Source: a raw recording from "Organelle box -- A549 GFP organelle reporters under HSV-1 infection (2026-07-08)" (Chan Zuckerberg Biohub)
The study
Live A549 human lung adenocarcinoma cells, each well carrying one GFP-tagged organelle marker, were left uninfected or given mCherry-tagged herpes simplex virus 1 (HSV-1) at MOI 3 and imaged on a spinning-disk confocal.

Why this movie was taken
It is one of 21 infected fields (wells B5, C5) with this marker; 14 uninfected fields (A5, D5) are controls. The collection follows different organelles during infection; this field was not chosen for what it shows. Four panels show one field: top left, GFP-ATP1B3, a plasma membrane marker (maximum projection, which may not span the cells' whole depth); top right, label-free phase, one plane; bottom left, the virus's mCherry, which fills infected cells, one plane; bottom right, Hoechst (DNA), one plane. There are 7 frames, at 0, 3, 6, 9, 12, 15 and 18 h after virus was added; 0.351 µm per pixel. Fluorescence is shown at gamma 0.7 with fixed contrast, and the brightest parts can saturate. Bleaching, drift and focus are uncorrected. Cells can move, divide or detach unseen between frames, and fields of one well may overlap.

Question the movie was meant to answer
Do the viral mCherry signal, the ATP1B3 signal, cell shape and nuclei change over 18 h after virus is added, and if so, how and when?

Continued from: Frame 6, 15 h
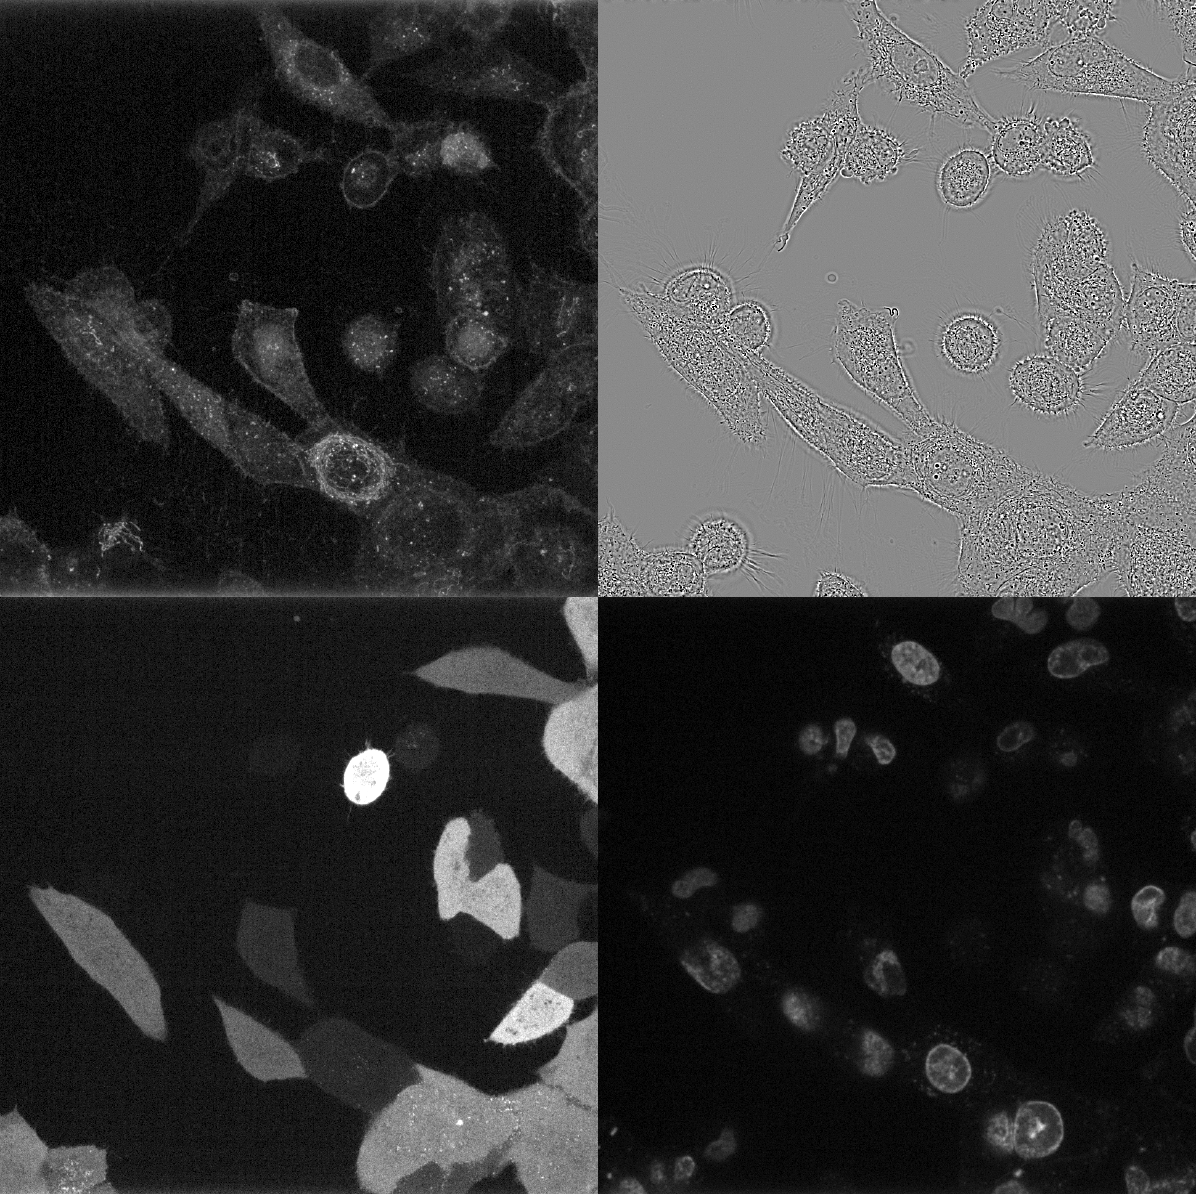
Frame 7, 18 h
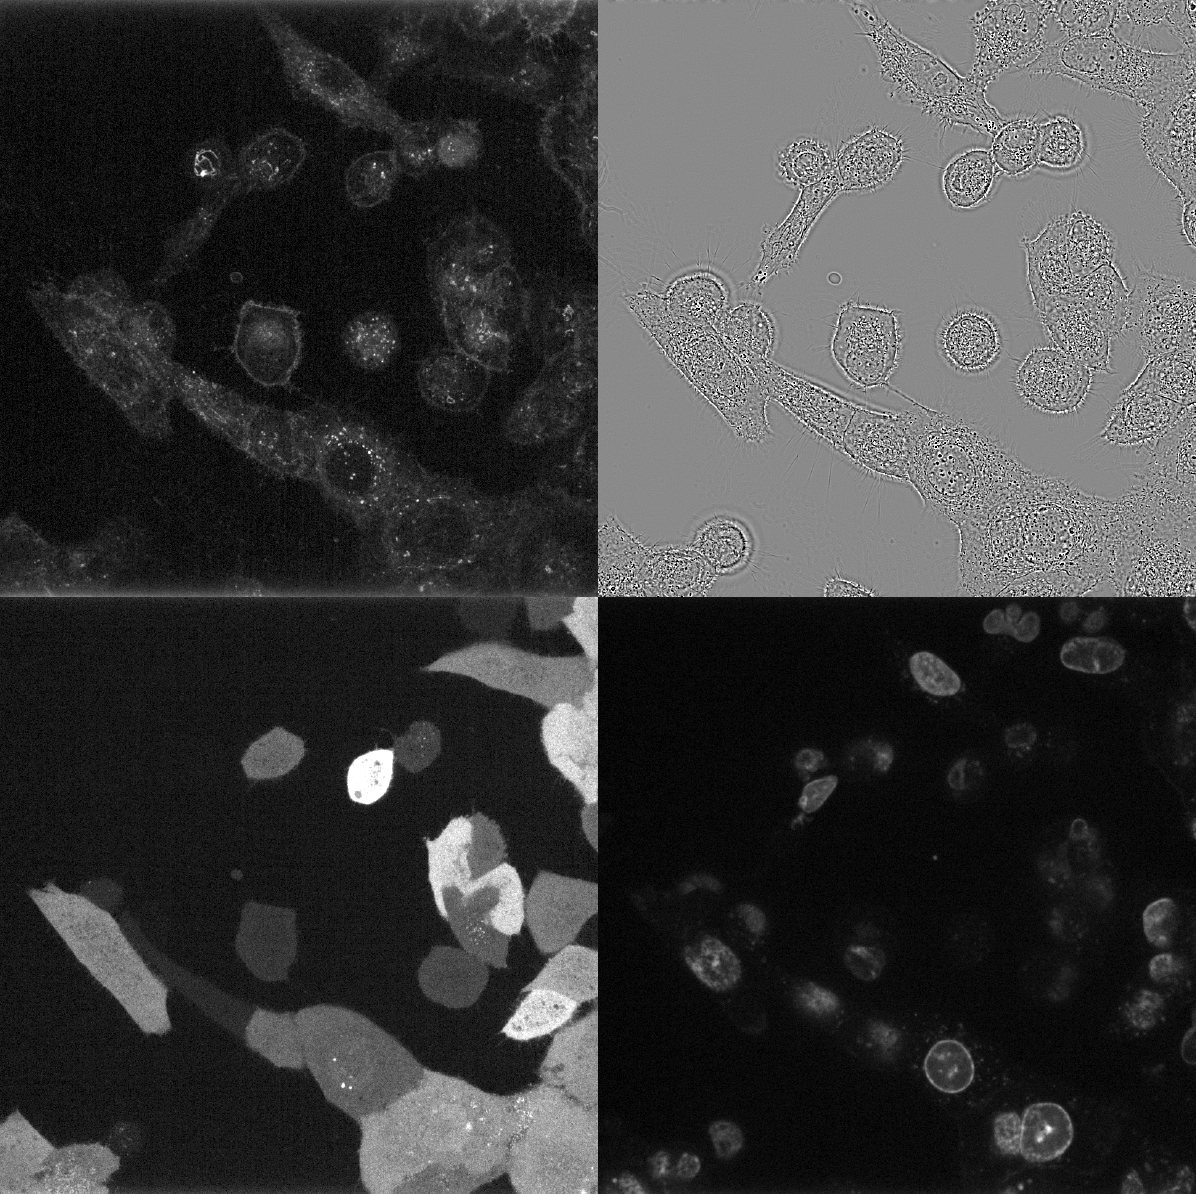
Viral gene expression continues to recruit cells and intensify. The round cell at the right cluster's lower edge, spread at 12 h and round but dark at 15 h, is now clearly mCherry-positive, so there rounding preceded detectable reporter. One of the round left pair has brightened, and the stretched cell leading to the lower group is newly faint. The central round cell, rich in ATP1B3 puncta, and the spread upper cell with a textured nucleus remain dark.

In the newly positive cell beside the large lower-right cells, mCherry rises while the granular ATP1B3 ring resolves into separate perinuclear puncta. That weakens ER retention and favours dispersed Golgi or endosomes; HSV-1 fragments the Golgi in Vero and HEp-2 cells (cited in PMC5572415). ATP1B3 also forms bright coils in a small, mCherry-dark upper-left cell. The ringed cell's nucleus keeps its DNA rim and now contains bright mCherry foci within it.

The compact central cell has retracted again, trailing a thin fibre, and the middle lower cell has shortened. The latter now nearly matches its neighbour in mCherry, but a faint boundary remains, so fusion is not shown there. No mitosis is seen, whereas uninfected fields are still dividing. By 18 h infection is widespread but asynchronous, with many positive cells still attached.

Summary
HSV-1 delivers its genome to host nuclei, where it replicates and redirects cell resources. Here mCherry reports viral expression and ATP1B3, a subunit of the sodium pump, reports surface and trafficking membranes. At 0–3 h the A549 cells spread, migrated and divided, with no detectable mCherry. A faint haze appeared in one compact cell at 6 h and became strong by 9 h, when several others turned positive. Expression then intensified and recruited more cells through 18 h, out of step even between neighbours. Cells began to pull apart at 6 h, and from 9 h many retracted or rounded, leaving fine fibres, though some re-spread. No mitosis was seen after 3 h. DNA moved to the nuclear rim in several infected cells, as expected if viral replication compartments displace chromatin. ATP1B3 dimmed and changed from border and granular perinuclear signal towards puncta and curved structures, probably Golgi or endosomal. One pair of cells in the right cluster probably fused between 9 and 12 h. Many infected cells remained attached at 18 h; one cell blebbed at 12 h, but its death is not shown.

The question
The movie answers largely yes. mCherry clearly changes: absent at 0–3 h, faint in one cell at 6 h, established at 9 h and widespread by 15–18 h. Cell cover falls from about 70% of the field at 3 h to about 50% by 15–18 h, while three uninfected fields fill to near confluence and keep dividing, and two other infected fields also retract. Retraction therefore goes with infection, although individual mCherry-dark cells round and some positive cells stay spread. Chromatin margination is clear in the large lower-right cell from 9 h and in its neighbour and an upper-right cell at 15–18 h; single-plane Hoechst leaves many nuclei unclear. Mean ATP1B3 signal within cells drops by about two thirds over 18 h, against about 10–25% in the uninfected fields, so bleaching is not the main cause; lost synthesis, degradation and changed shape or focus remain possible. Its puncta become denser here but not in uninfected fields, though some cells had puncta at 0 h and projection and dimming complicate this. Three-hour sampling limits timing, and mCherry cannot show which dark cells are infected.

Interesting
1. One cell at the right cluster's lower edge was spread at 12 h, round and mCherry-dark at 15 h, and positive at 18 h; many others retracted while dark. Early infection or signals from infected neighbours could loosen adhesion. The order in this cell is fairly certain, the cause is not. Stain ICP4 and compare with UV-inactivated virus.

2. The cell beside the large lower-right pair was mCherry-dark at 12 h, had a DNA rim and an ATP1B3 ring at 15 h while mCherry was faint, and by 18 h the ring had become puncta. Nuclear takeover may accompany Golgi dispersal. I am moderately sure of the sequence, in one cell. Image every 10 minutes with Golgi, endosome and ICP8 markers.

3. mCherry itself forms bright foci, although it otherwise fills cells. In two cells with rimmed DNA (9 h and 18 h) foci lie inside the nuclear outline, so lysosomes do not explain those; others lie in cytoplasm or near cell borders. Uninfected fields have almost none, so ordinary autofluorescence is unlikely. Reporter gathering at viral or damaged nuclear structures is a guess. Test in 3D with ICP8 and capsid markers and an untagged virus.

